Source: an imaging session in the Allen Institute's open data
# Somatostatin cells in four visual areas: at rest, two areas burst while V1 stays quiet

A mouse sits still in front of a blank grey screen. In its primary visual cortex, the inhibitory neurons that make somatostatin are almost silent. In a nearby visual area, cells of the same class burst together about six times a minute, usually as the pupil briefly widens. A typical burst is larger than most of those cells' responses to a photograph.

The areas part company during vision too. One well-learned picture barely moves the somatostatin cells of primary cortex, yet drives those of the bursting area almost normally, and a film recruits the areas at different moments. In this mouse, somatostatin cells share some rules everywhere, but each patch of cortex calls on them at its own times.

## The cells and the experiment

Somatostatin (Sst) cells inhibit the dendrites of pyramidal cells, the excitatory neurons of cortex. Other work shows that they pool excitation from many nearby pyramidal cells, through synapses that strengthen during sustained firing. In primary visual cortex (V1) they prefer large, high-contrast patterns (Adesnik et al., 2012; Millman et al., 2020). They inhibit, and are inhibited by, a second class of interneuron, the VIP cells. Sst activity can therefore be read roughly as a sign that the local excitatory network is strongly driven and is being restrained.

Here 81 Sst cells were imaged at once in a male mouse about five months old, head-fixed on a running disc: 25 in V1, 20 in the lateromedial area (LM), 20 in the anterolateral area (AL) and 16 in the anteromedial area (AM). Each area was sampled at two depths, near 170 and 270 micrometres, about 11 times a second. Twelve further outlines were set aside as probable ghosts of cells at the other depth. Activity is given as ΔF/F, the percentage rise of a calcium indicator's fluorescence above rest.

For an hour the mouse watched eight familiar pictures. One flashed for a quarter of a second every three quarters of a second, and the mouse earned water by licking when it changed to another. For the first time in this animal's training, an occasional flash was left out. The mouse often licked prematurely, but reported 65% of changes during the first 44 minutes, against 3 licks on 18 sham changes, and then largely stopped working. Grey screens preceded and followed the task, and ten showings of a 30-second film ended the session.

## With nothing on the screen, AL and AM burst

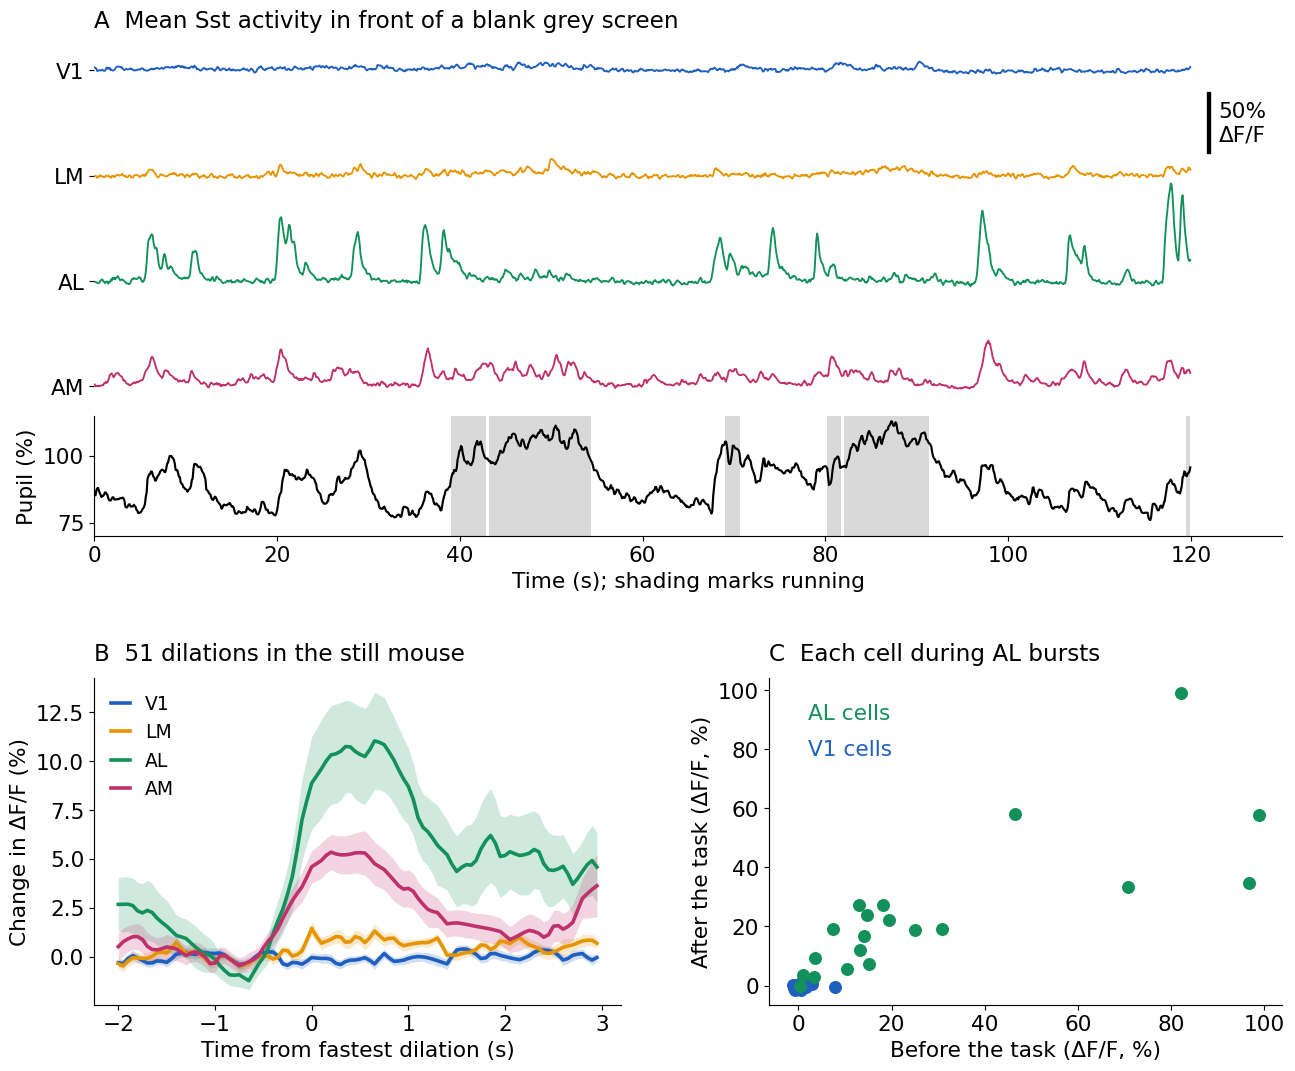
In eight minutes of grey screen, the AL population produced 46 bursts, counted as peaks of its mean activity above 12% ΔF/F. AM produced 36, LM two and V1 none. A typical AL burst lasted one second, recruited 45% of the cells and peaked at 26%, a level that the same population reached on only one picture flash in ten. Bursts were three times larger at the shallower depth, where visual responses were also about one and a half times larger. Twenty of the AL bursts fell within a second of an AM burst, where chance would give seven or eight.

The pupil widened around 72% of AL bursts, compared with 30% of arbitrary moments. The link survived without running, licking or rapid eye movements. During 51 such quiet dilations, AL rose on average by 10% ΔF/F, AM by 5%, LM by 1% and V1 not at all (panel B), although about half of the dilations did little even in AL. Fourteen of the 20 AL cells rose significantly, and none of the 25 V1 cells. A wide pupil alone was not enough, since AL stayed fairly quiet through sustained running, when the pupil was widest. Brain movement is an unlikely cause: the V1 image shifted just as much during bursts and showed no signal.

The same AL cells dominated the bursts before and after the task, an hour apart (correlation of burst size across cells, 0.77; panel C). The bursts did not resemble the average response to the pictures (0.10). They did share something with vision. In AL and AM, pairs of cells that fluctuated together on grey also did so from flash to flash (0.56 and 0.71). This suggests standing groups of cells with common input, rather than replay of the task.

Rapid dilations are known to track noradrenaline axons in cortex (Reimer et al., 2016). The higher-order visual thalamus, a major input to the higher areas, also fires more with whisking and arousal (Petty et al., 2021). A plausible guess is that such an input excites AL and AM when the resting mouse stirs. Dilation and burst began at about the same time, and a small brain movement came just before, so a twitch of the face or body probably accompanied them. The AL and AM cells might even have been seeing the mouse's own whiskers move. This session cannot separate those explanations.

## One picture leaves the V1 cells almost silent

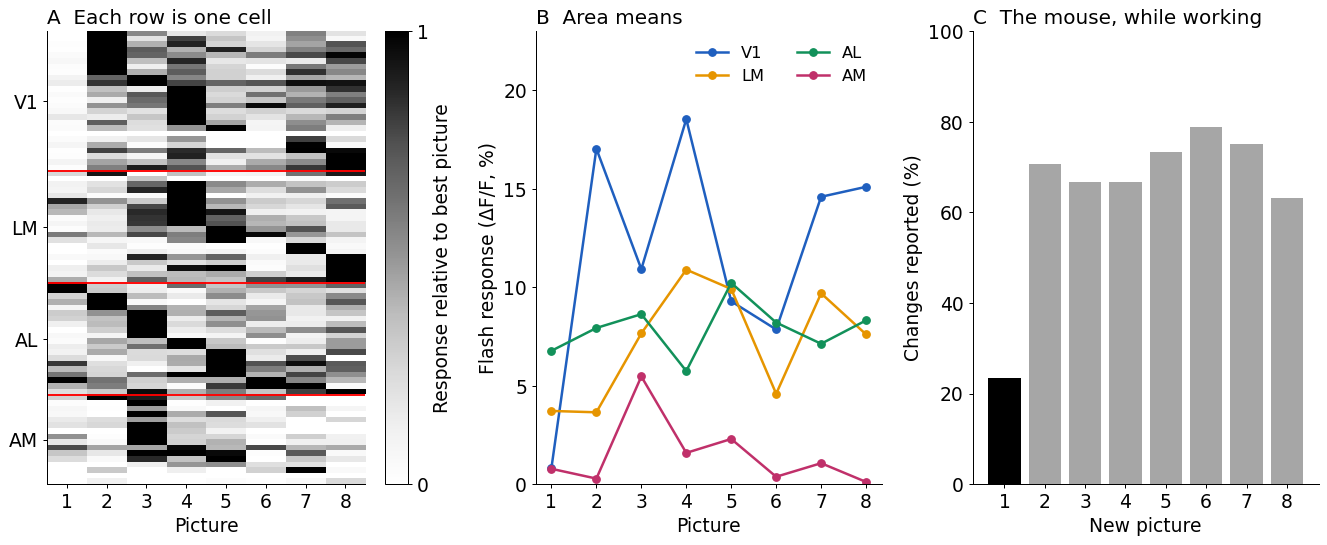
Flashes excited 73 of the 81 cells. A typical cell in V1, LM or AL responded detectably to six or seven of the eight pictures, though only about three drove it to at least half its best response. A typical AM cell responded to two. On held-out flashes, the cells of V1, LM or AL alone identified the picture about 80% of the time, AM 47%, and all cells together 97%, against a chance level of 12.5%.

The V1 cells shared a blind spot. Picture 1 raised their activity by 0.8% ΔF/F, against 13% for the other seven, and it was the weakest picture for 21 of the 25 cells. The gap held whether the mouse ran or sat, and across its usual eye positions. The same picture evoked half the usual response in LM and 84% of it in AL. More generally, V1 cells tended to agree about which pictures were effective (mean correlation between their preferences, 0.44), while AL cells did not agree at all (−0.01).

The mouse also had trouble with this picture. While working, it reported only 4 of 17 changes to picture 1, against 86 of 122 changes to the others, or 24% against 70% (p = 0.002, allowing for eight pictures). A strong Sst response in AL was evidently no guarantee of a lick.

The simplest explanation is that picture 1 has little contrast or fine detail in the part of the scene that this patch of V1 views. Cells that need strong pooled excitation would then fail together, while AL, which is known to favour coarser patterns, could still respond. The pictures were not available to check this. The match with behaviour could be coincidence, since among the other seven pictures a larger V1 response did not mean better detection. Indeed, once picture, running, pupil and time in the session were allowed for, Sst responses were not reliably larger on reported changes than on missed ones in any area.

## The V1 cells are the last to rise

Visual signals are usually described as passing from V1 to the higher areas, but Sst recruitment did not follow that order. The population response reached half its peak 85 milliseconds after flash onset in LM, 94 in AM, 108 in AL and 125 in V1. The first rise showed much the same order, at about 55 milliseconds in LM and 80 in V1. Within V1 and AL, early cells stayed early and late cells stayed late across independent halves of the trials (rank correlations about 0.8).

The end of a flash also divided the areas. At least ten of the 56 higher-area cells rose again just after one or more of the pictures disappeared. No V1 cell did.

These times include the indicator's delay, and differences of 20 milliseconds or so deserve caution. They do not show that information reaches LM first. More probably, V1 Sst cells need excitation to accumulate for longer before they fire strongly, while those in LM reach their peak sooner from a briefer input.

## Running doubles the response to pictures

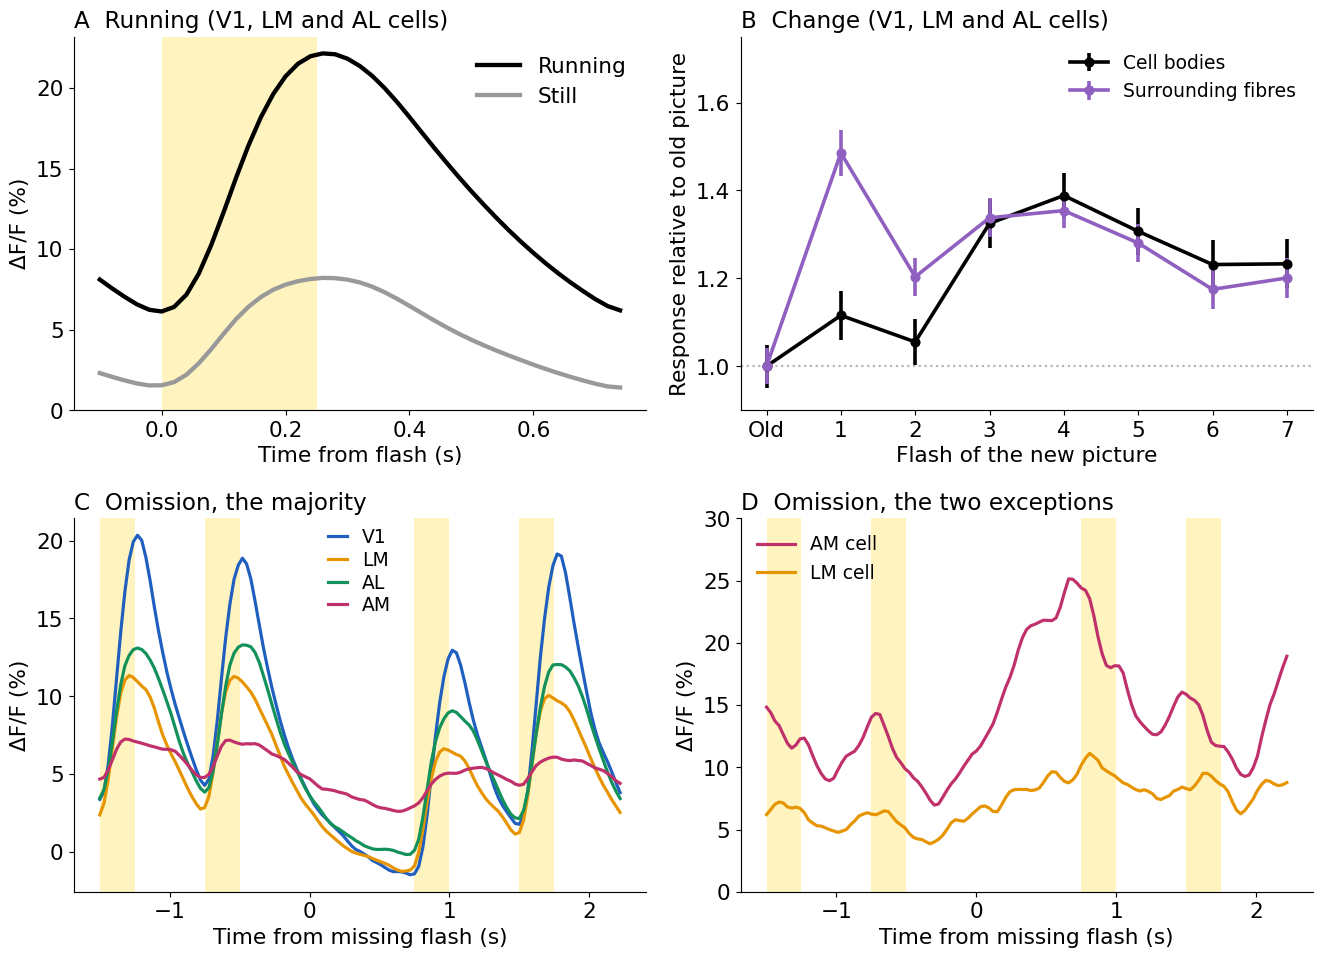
When the mouse ran, the rise evoked by a flash grew from 6.6% to 15.8% ΔF/F in V1, from 4.2% to 10.0% in LM and from 5.2% to 10.7% in AL. Of the 65 cells in these areas, 61 responded more. The effect appeared in all twelve five-minute stretches of the task, so slow drift does not explain it. With pupil size, licking, picture and time accounted for, running still multiplied responses by 1.6 to 1.8. In AM, running raised overall activity, but its effect on the small flash response was inconsistent.

In V1 this boost needed something to look at. During the 45 seconds of running on grey, 24 of the 25 cells averaged only 0.5% ΔF/F. The remaining cell, at the deeper level, was strongly active during running before the task, though not after it, and was not excited by flashes. Brief dilations followed a similar rule. They did nothing to V1 on grey, but raised it by 2.5% during the task. The AL response to dilations moved the other way, falling from about 10% on grey to 3% among the flashes.

Running is known to enhance V1 Sst responses to large stimuli (Dipoppa et al., 2018), and this session shows a similar gain in LM and AL. The probable mechanism is that running amplifies the visual responses of pyramidal cells, which pass the increase on. A simple scheme in which running switches Sst cells off, by way of VIP cells, does not fit these responses.

## A new picture recruits the cells over several flashes

The change of picture is the event that earns water, but on average the Sst cells marked it only weakly. Across V1, LM and AL, the first flash of a new picture evoked 12% more than the last flash of the old one, which is within uncertainty (95% interval, −2% to 27%). Only AL showed a clear increase. The average blends a rise of 29% on reported changes with none on missed ones, although those trials also differed in picture and in the mouse's state.

Responses then grew. The third and fourth flashes evoked 22% more than the first (interval, 13% to 32%; panel B above). Thirty cells built up significantly and five declined. Reward and movement do not account for this, because the growth was 27% across 62 changes during which the mouse neither licked nor ran. The gain was temporary, and by about the tenth flash responses were back to the size of the first.

The faint fluorescence around the cell bodies, presumably from Sst dendrites and axons, behaved differently. It jumped by 49% on the first flash and was smaller on later ones. Cell bodies rose by only 19% even with this background left in, so the contrast is not just a product of removing it.

One guess is that a change does deliver extra excitation to Sst dendrites, but inhibition briefly keeps the cells from firing more. The fibres could equally belong to deeper Sst cells with different habits. In either case, the cell bodies at these depths peak two to three seconds after the change, long after the mouse's typical response at 0.46 seconds. A related build-up over seconds has been reported for familiar gratings in V1 (Hayden et al., 2021).

## Missing flashes excite only two cells

Although omissions were new to this mouse, they caused no population response. Activity simply ran down, and 66 of the 81 cells fell significantly below their usual level between flashes (panel C above). The longer rest brought no rebound either. The next flash peaked lower than usual, mostly because it started from a lower level. Its rise was unchanged, or 13% to 20% smaller when leftover calcium from the preceding flash is allowed for.

Two cells, one in AM and one in LM, did the opposite. They began to climb before the missing flash was due and continued until the next picture arrived (panel D). The AM cell reached 23% ΔF/F, against 9% after an ordinary flash, and responded as strongly to early omissions as to late ones. It was just as active on plain grey. The same two cells later ran counter to their neighbours during the film (correlation about −0.5 for each), becoming active when the rest fell quiet.

Their ramps resemble those described for VIP cells in this task (Garrett et al., 2020). Their early start and their behaviour in the film suggest that they need not be signalling surprise. They may just be released whenever the surrounding inhibition lapses. They could be an unusual Sst subtype, or other interneurons caught by the genetic label.

## The film brings out AL and AM, at different moments from V1

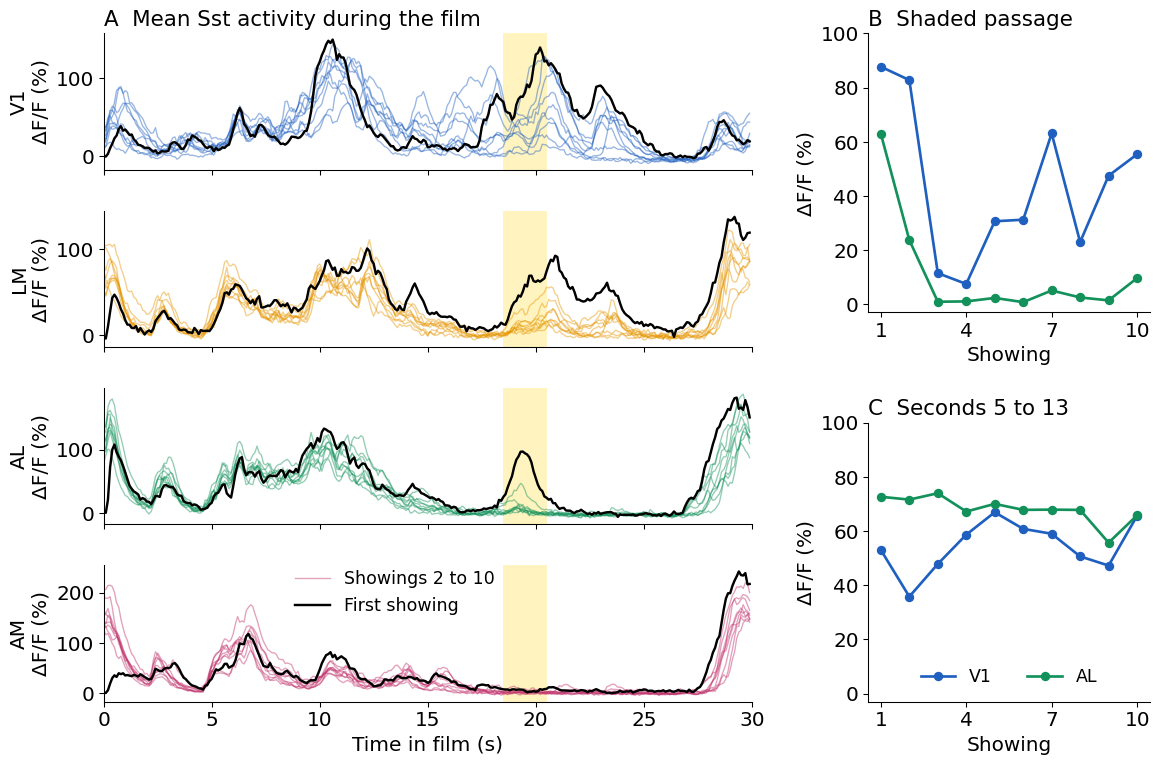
Mean activity was 7% to 11% ΔF/F during the task and 25% to 34% during the film. The mouse ran more during the film, and comparing running periods alone left a difference of 2.2 to 2.8 times. That could simply reflect pictures filling only a third of the time, but peaks were higher as well. The median cell's film peak exceeded its peak for its best picture during running by 1.9 times in V1, 2.4 in LM, 3.5 in AL and 5.2 in AM. Allowing for the calcium that piles up in a long response brings the V1 figure down to roughly 1.4, but leaves about 3 in AL and 4 in AM. The AM cells, which responded weakly to most pictures, gave the largest population response of all, averaging 176% near the end of the clip.

Nearly all the cells followed the film reproducibly, but the areas favoured different moments. The time courses of LM, AL and AM resembled one another (correlations 0.75 to 0.89). V1 matched LM at 0.57, AL at 0.43 and AM at only 0.08. Thirty-three of the 56 higher-area cells peaked in the three seconds around the end of the clip, compared with one V1 cell. The mouse often slowed at that point, but the peak remained when it kept running. Without this one moment, the areas formed a chain from V1 through LM and AL to AM, and LM resembled V1 (0.74) more than it did AM (0.57).

Sustained, moving input should suit synapses that strengthen with use, and the higher areas may share a preference for some kind of motion in the closing scene. Differences in the part of the screen each patch views could also contribute.

## One passage drives AL strongly on only two showings

About 19 seconds into the film, the AL cells responded at 63% ΔF/F on the first showing and 24% on the second. They never again exceeded about 10%. In 17 of the 20 cells, the first response was larger than any of the last eight. LM showed a similar fall. This was not bleaching or loss of focus, because the AL response to seconds 5 to 13 barely changed, from 73% on the first showing to 66% on the last. The closing peak weakened somewhat but stayed large.

Behaviour, however, changed along with the response. The mouse had stopped running on the third showing, when AL fell to 1%, and was looking elsewhere on six of the remaining seven. The V1 response came and went with these shifts. Only on the seventh showing did the mouse run and look where it had on the first two. V1 then recovered to 63%, from an initial 88%, while AL reached only 5%.

Those three comparable showings hint at rapid habituation, which would run opposite to the growth of Sst responses with familiarity over days (Hayden et al., 2021). A modest loss of excitation could have this effect if the passage only just carried the cells over threshold. The evidence is thin: it is one passage, noticed after the fact, and the pupil was wider on the seventh showing than on the first two.

## What this adds up to

In this mouse, the V1 Sst cells behaved much as the standard account predicts. They needed an effective visual stimulus, rose together and were amplified by running. The AL and AM cells were often strongly recruited when the resting animal stirred, with V1 Sst cells silent, and they responded far more to moments of the film than to any picture. If their calcium signals reflect inhibitory output, pyramidal dendrites in these higher areas receive pulses of Sst inhibition during quiet waking that those in V1 are spared. Each area was represented by one small patch in one animal, so whether the difference belongs to the areas or to the parts of the visual field sampled remains open.

